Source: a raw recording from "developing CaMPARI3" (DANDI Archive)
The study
CaMPARI is a fluorescent calcium sensor that violet light converts permanently from green to red while calcium is high. It also dims reversibly when it binds calcium, the opposite sign to GCaMP. The authors expressed CaMPARI1 and candidate variants in mice with viral vectors and compared them by two-photon imaging of living visual cortex.

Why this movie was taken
It is one of many recordings made to compare variants, not chosen for what it shows, and may be uneventful. Living mouse phpV7-6 expresses variant 7 after retro-orbital injection of a PHP.N-capsid virus; 950 nm, 160 um deep by the recording's name. It was recorded during visual stimulation, type and timing not stored. Left: fluorescence (darker when calcium rises). Right: same area, fall below each pixel's 85th percentile in this clip, in noise units, 1 (black) to 12 (white). 150 frames, 0-59.6 s, 12 raw frames averaged per frame (about 0.4 s); smoothed in time and space, more strongly in space on the right. A 172x172 px crop of 512x512, placed to include the clearest local dip in the authors' traces. Scale not recorded. No motion or bleaching correction: mottle is noise, and movement, bleaching, stray light or vessel shadows can show.

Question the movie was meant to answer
Does this variant's fluorescence change during visual stimulation, and if so where, when and in which direction?

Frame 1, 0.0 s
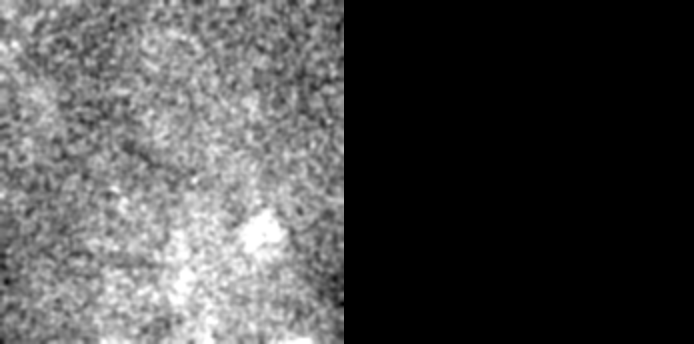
Neurons in the superficial visual cortex of a living mouse, probably upper layer 2/3 at this depth, carry CaMPARI variant 7, delivered through the blood by a capsid that crosses the vessel wall into the brain. When visual input drives such a neuron to spike, voltage-gated channels admit calcium, pumps and buffers clear it over hundreds of milliseconds to seconds, and sensor that binds calcium dims, then recovers. Activity should therefore appear as a transient loss of fluorescence. The recording tests whether this variant dims enough, during visual stimulation, to be seen in vivo; the permanent violet-driven conversion is a separate property.

At the start, sensor fluoresces diffusely throughout the tissue, as expected if axons and dendrites too fine to resolve fill the space between cell bodies. One compact bright patch is probably a strongly expressing soma, though brightness alone mixes expression level with low calcium. A thin dark streak may be a capillary or its shadow, since blood carries no sensor.

No region has fallen measurably below its own bright level: the dip map is empty. That fits a network near resting calcium, but sensor not yet bleached would also start bright, so the quiet baseline is provisional.

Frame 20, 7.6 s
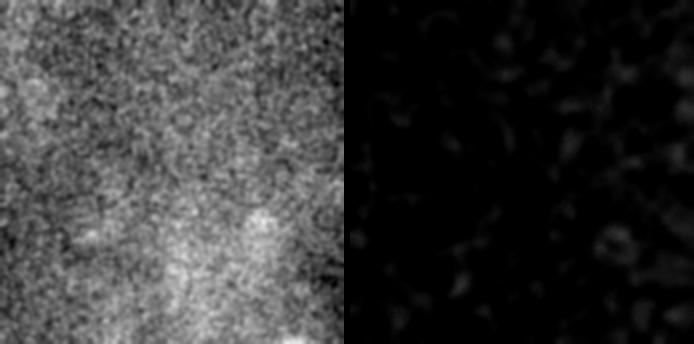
The whole tissue loses fluorescence fastest of all at the very start: the field mean falls about 8% in the first 7 s, half of it by about 2.8 s. A loss that steep and front-loaded, shared by every structure, is what fast initial bleaching would give; synchronous firing is unlikely. The dip map hardly shows it, because it measures each point against its own later level.

The strongly expressing soma then does something of its own. It stands about 15% above its surroundings until 5.6 s, its interior dims first, and by 7.6 s its excess has dropped to about 10%. That is the direction expected if calcium is rising in it, and no ordinary patch of neuropil changes this much. The dip map shows a faint ring, but the centre has faded at least as much as the rim, so the ring does not mean a spared nucleus.

A spiking response is not established. The tissue shifts sideways by less than a tenth of the soma's width while the cell fades; that is too little to cause the fade, but it shows the brain moving, and an unseen axial slide could dim the cell. The second, fainter soma across the field also loses contrast by 7.2 s, which favours a shared cause.

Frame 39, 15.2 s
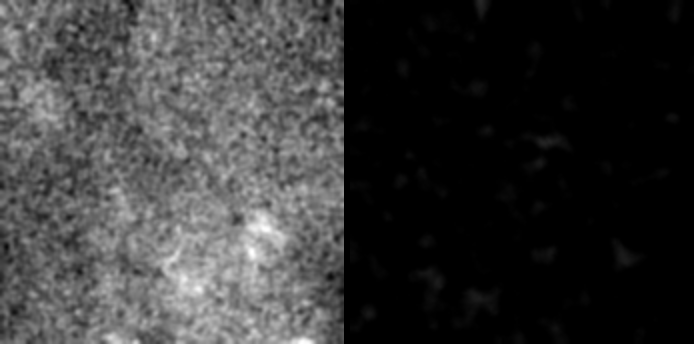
The strongly expressing soma dims a little further and then regains part of its fluorescence. At 8.0-8.4 s the dip spreads from a ring over the cell's centre, the low point of the event, with the soma only about 9% brighter than its surroundings. By 9.6 s it is back to about 12%, roughly half of what it lost. Bleached sensor would not recover, so calcium being pumped out and the sensor releasing it is possible. A fall over 2-3 s and a return within 1.5 s would need quick release, whereas CaMPARI1 is known for slow calcium unbinding [PMC6202339].

Movement remains a serious rival. The tissue's small sideways shift reverses by about 9 s, just as the cell returns, and the second soma, dim at 7.2 s, brightens sharply by 8.8-9.2 s. The first soma does not return as the filled patch seen at the start, but as an uneven rim around a dimmer centre at times, and looks fragmented by 15.2 s, when a thin bright process, perhaps a neurite, appears beside it.

The neuropil regains about 1% by 11.6 s, slips back and recovers again by 15.2 s. These reversible swings need something besides bleaching, such as movement or blood volume. Scattered dips show no coordinated response.

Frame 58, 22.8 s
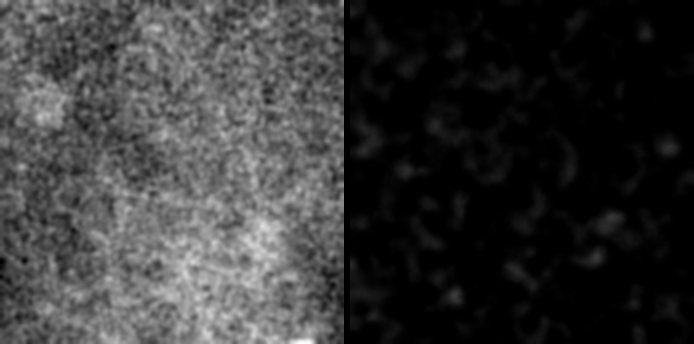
The neuropil holds almost steady through this interval, falling only about 1% and in two shallow swings: dips thicken around 18.4 s, thin out by 20.8 s and thicken again from 21.6 s. Bleaching has therefore slowed greatly since the first seconds, and nothing here looks like a synchronous visual response.

The strongly expressing soma is compact and at its most distinct at 17.6 s, shows a bright rim around a dark centre at about 19 s, probably cytoplasm around an unlabelled nucleus, then slowly loses contrast to 22.8 s. This slide is about 2% of local brightness, spread over several seconds, and patches of plain neuropil fluctuate as much, so it is a weak candidate for a second calcium rise.

The probable soma across the field does the opposite, becoming a clearer, rounder body by 22.8 s. The opposition is strong from about 20 s. Falling calcium there could brighten it, but a tilt or axial movement could bring one cell into focus while the other leaves it. The thin process seen at 15.2 s is no longer distinct by 16.4 s, which also fits movement, or noise.

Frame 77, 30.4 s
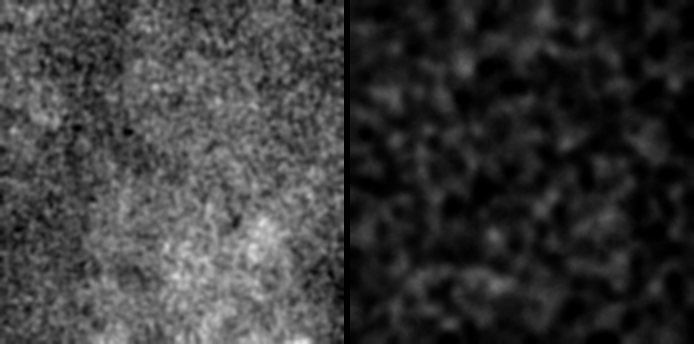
The neuropil dims across almost the whole field, with no cell or pathway leading, and much of the loss comes as a step. The field mean drops about 1.5% between 22.8 and 24.0 s, turning sparse dips into a mesh, then declines more gently, to about 3% by 30.4 s. Slow bleaching can carry the gentle part but not the step. A small axial shift, more light-absorbing blood, or a diffuse rise in neuropil calcium could make the step. In mouse visual cortex even calcium-blind GFP dims when gratings appear, because blood absorbs more light [PMC12119086].

The strongly expressing soma regains a bright, compact part by 24.0-25.6 s and stays visible. The soma across the field meanwhile fades by 25.2 s, then becomes clear again at 28.8-29.2 s, just when the first soma weakens. Their opposite swings repeat, so they are not a single chance flicker. Separate calcium fluctuations could do this, but a rocking tilt of the imaged plane would do it more simply. Neither cell shows a distinct, sustained dip, so a visual response is still unproven.

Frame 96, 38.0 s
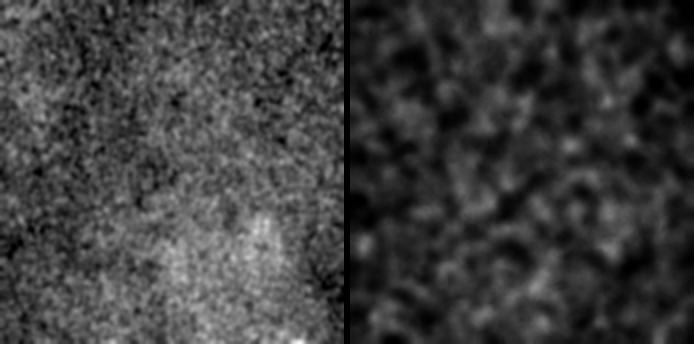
The neuropil regains a little fluorescence and then dims by another step, again almost everywhere and with no cell leading. The easing lasts from about 31.6 to 33.6 s; the field mean then falls about 1.7% by 36 s and levels off to 38.0 s, leaving a stronger mesh than at 30.4 s. Individual patches still change place between frames, so no one structure is dimming steadily. Bleaching may supply the underlying trend, but a pause, a drop and a plateau need a reversible influence on top, perhaps axial movement or blood volume; a shared fall and rise in neuropil calcium cannot be excluded.

The strongly expressing soma stays recognisable throughout, compact at 34.4-36.8 s and only somewhat fainter and patchier at 38.0 s. It shows no distinct dip, so nothing here suggests a strong calcium rise in that cell. The probable soma across the field loses about half its contrast at 30.8-31.2 s and recovers by 33.6 s, while the first soma hardly changes. That could be a brief calcium rise in one cell, but a change of this size is close to what neuropil patches show by chance. A visual response is still not separable from background loss.

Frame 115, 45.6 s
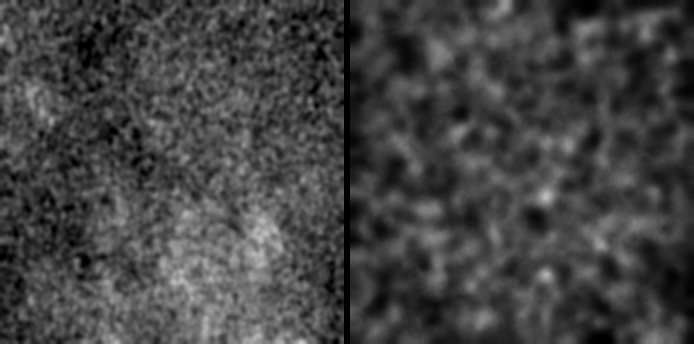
The neuropil regains a little fluorescence and then dims more strongly than before: its weak dips thin out at about 38.8-40.4 s, thicken from 41.6 s and cover nearly the whole field by 44.4-45.6 s. Bleaching can explain the underlying loss, but not the easing. Another small reversible swing, about half a percent, again points to a shared influence such as axial brain movement or blood volume, though diffuse neuropil calcium remains possible.

The strongly expressing soma stays bright through 43.2 s, then looks fainter and patchier at 44.4 s, when a dip patch covers part of it and its flank. By 45.6 s the cell is brighter and the patch has shrunk, although the neuropil remains dim. A brief calcium rise would do this, but comparable patches appear elsewhere at 44.4 s and the cell's contrast falls by no more than patches of plain neuropil fluctuate, so it cannot be told from noise. One neuropil spot near the soma dims at 41.6 s and again at 44.4-45.6 s, perhaps a local process, perhaps noise. The probable soma across the field stays faintly visible, without a clear dip.

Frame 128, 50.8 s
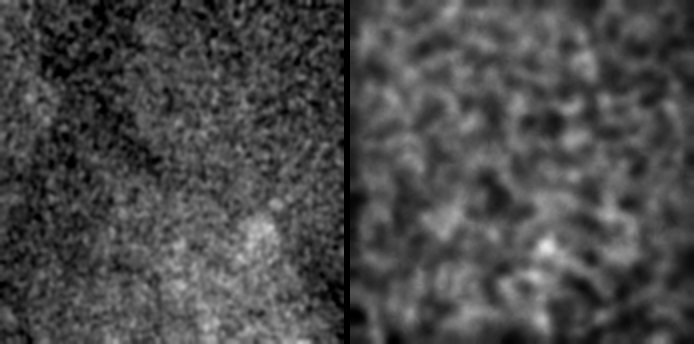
The neuropil pauses and then dims again across almost the whole field: fluorescence is flat to about 48.4 s, then falls about 1.4% to form the densest mesh so far by 50.0-50.8 s. No pathway leads, so bleaching plus a shared fluctuation in focus or blood volume still explains this best.

The strongly expressing soma looks softer and less compact from 46.8 to 48.8 s, when a dip patch covers it while the neuropil is holding steady. It loses about 2% of local brightness, centre more than rim, and by 50.0-50.8 s it is compact again. A calcium rise would dim the cell and spare its surroundings in this way. However, patches of plain neuropil reach similar dips by chance, and a stronger one appears beside it at 47.2 s and is gone by 48.0 s.

The dark streak, probably a capillary or its shadow, almost disappears at 47.6-48.0 s and becomes distinct again from about 49 s, along with the soma. Two unlike structures blurring and sharpening together suggests a small axial shift, which weakens the case for calcium. A strong dip spot beside the soma at 50.8 s is too new to interpret.

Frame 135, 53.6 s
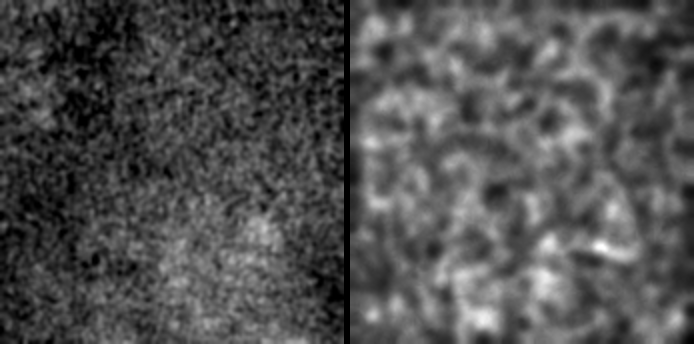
The neuropil dims further, and the strongly expressing soma, clearest at about 52.0 s, loses contrast after 52.8 s, chiefly around its rim. A narrow band of dimming spreads beside and below it at 52.0 s, then sharpens by 53.2-53.6 s into a bright crescent along its lower edge, the strongest dip anywhere in the field at that moment. A calcium rise throughout the cytoplasm should dim the whole rim or body, as whole-cell dimming does in a strongly responding CaMPARI neuron, so one edge alone is not the expected pattern. Local calcium in a neurite along that edge cannot be excluded.

A simple sideways displacement does not explain the crescent well: the tissue moves hardly at all, and if anything toward the dimmed edge, which should brighten it. A slide in depth could remove one edge of a rounded cell without moving it sideways. The probable capillary streak does not blur over this period, so it gives no support for a focus change here.

The dip spot left open at 50.8 s lasts until 51.6 s, then merges into the band, so it is no clear independent response. Another patch, in neuropil well below the soma, strengthens from 52.8 s as the background loss deepens; it is at most a candidate for local activity.

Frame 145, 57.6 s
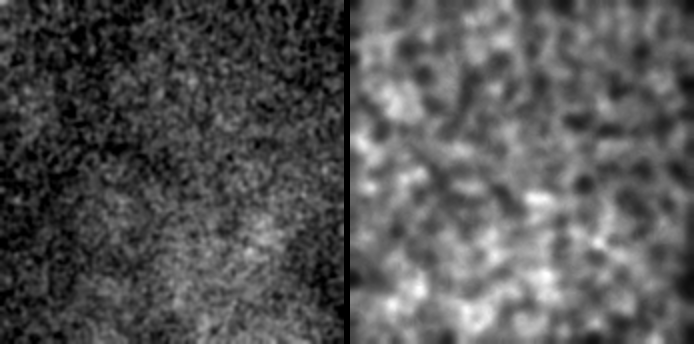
The strongly expressing soma shows a ring of dimming around a brighter centre, but it is poor evidence for a calcium rise. The crescent along its lower edge weakens after 53.6 s as dimming spreads up its flank, and a ring surrounds the centre from 55.6 s, clearest at 56.8 s and gone by 57.6 s. Through 53.6-56.4 s the cell as a whole keeps the same contrast. The ring completes itself because the centre brightens, by about half of its excess over the surroundings between 55.6 and 56.8 s, while the rim stays dim. Calcium binding can only dim this sensor. A plane sliding toward the cell's cap would lose the rim and keep a small bright core, which is how the soma looks at 56.4-57.2 s; noise can also make rings nearly this strong.

The soma across the field dims more than the first one here: it drops to about 3% above its surroundings at 55.2-55.6 s and partly recovers by 56.4 s. This is its deepest dip and a candidate for a brief calcium rise, although a few percent of plain neuropil patches fall as far at some time.

Neuropil recovers slightly until 56.4 s and dims again by 57.6 s. The patch below the soma fades from 55.6 s and returns only with that background, which makes local activity there less likely.

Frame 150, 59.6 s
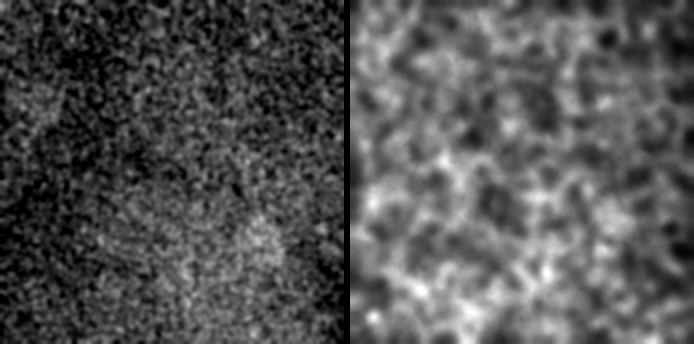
The neuropil ends the recording dimmed across nearly the whole field, but the loss is uneven and the field mean is level over the last 2 s. Rounded islands below and beside the capillary region regain fluorescence from about 58.8 s while strips between them stay dim. Bleaching cannot restore sensor, so movement, local calcium clearance or noise is superimposed; the islands emerge too late to test.

The strongly expressing soma dims briefly as a whole. A small dip spot at its edge at 57.6 s extends over its flank and centre by 58.0-58.4 s, when the cell is at its faintest against its surroundings, about 8% brighter, and it recovers to about 10% by 59.6 s. Centre and rim losing light together is closer to what calcium would do than a ring, but the change is no larger than chance fluctuations of neuropil. The other probable soma brightens from 57.6 s and is still rising at the end, so both cells gain contrast in the last second.

Overall, the first soma's fall and partial recovery between 6 and 10 s is the one change that clearly exceeds noise. It has the direction expected for calcium, but movement accompanied it, and no visual response is established. Stimulus times and motion correction would be needed.

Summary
Layer 2/3 neurons (probably) carry variant 7, which should dim when spiking admits calcium and brighten as pumps remove it. Sensor fluoresces in one strongly expressing soma, a fainter probable soma across the field, and diffuse neuropil.

The whole field loses about 8% in the first 7 s, holds almost steady to 22.8 s, then dims by steps and pauses to end about 17% below its start. Bleaching can explain the early loss and the trend, but not the pauses and partial recoveries.

The strong soma stands about 15% above its surroundings, falls to 9% by 8.0 s and regains about half of the loss by 10 s. Its dip appears first as a ring, then covers the centre. Later changes (22.8, 44.4, 47-48, 58.4 s) are about 2%, no larger than chance in plain neuropil. At 56.8 s a ring appears because the cell's centre brightens. The second soma swings opposite to the first at 20-31 s but not consistently afterwards, and has its deepest dip at 55.6 s.

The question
The movie answers only partly. Fluorescence does change, mainly downward. The best local evidence is the strong soma at 6-10 s: this fall exceeds every patch of neuropil compared with it, and its partial return rules out bleaching alone. But the tissue shifted slightly over the same seconds, the second soma also dimmed and recovered, and the return took only about 1.5 s, so axial movement remains a full alternative. For comparison, in a recording of variant 17 from another mouse, one soma loses more than half of its excess brightness, centre and rim alike, and takes tens of seconds to recover fully. Nothing here is as clear.

The field-wide dimming is not a localised response, and the empty dip map at 0.0 s only means the tissue had not yet faded. In mouse visual cortex even calcium-blind GFP dims when gratings appear, through absorption by blood [PMC12119086], so a stimulus-locked field dip would still not prove calcium. Without stimulus times, no change can be called visual. Nor does this movie show that variant 7 fails to respond.

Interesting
1. The neuropil declines as a staircase, with partial recoveries near 11.6, 15.6, 20.8, 32, 39, 47 and 56.4 s. The gaps vary from about 4 to 11 s, so a regularly repeated stimulus is not evident; vessel-diameter changes, movement or irregular network activity could each contribute. Confidence in any one cause is low. Test: compare the field mean with stimulus triggers, tracked position, and a calcium-insensitive fluorophore in the same tissue.

2. The strong soma's two rings differ. At 7.2-7.6 s the ring soon fills in as the whole cell dims; at 56.8 s the centre brightens. Only the first has the direction expected of calcium binding, and a plane sliding toward the cell's cap suits the second. Confidence is moderate that the second is not calcium, low that the first is. Test: fast volumetric imaging with a nuclear marker, and rim and centre traces after motion correction.

3. The two probable somata change oppositely, repeatedly, at 20-31 s, then lose this relation. They could have different tuning or inhibit one another indirectly, but a rocking tilt is at least as likely. Confidence in a neural cause is low. Test: repeat trials with a structural marker showing each cell's focus, and map their visual preferences.

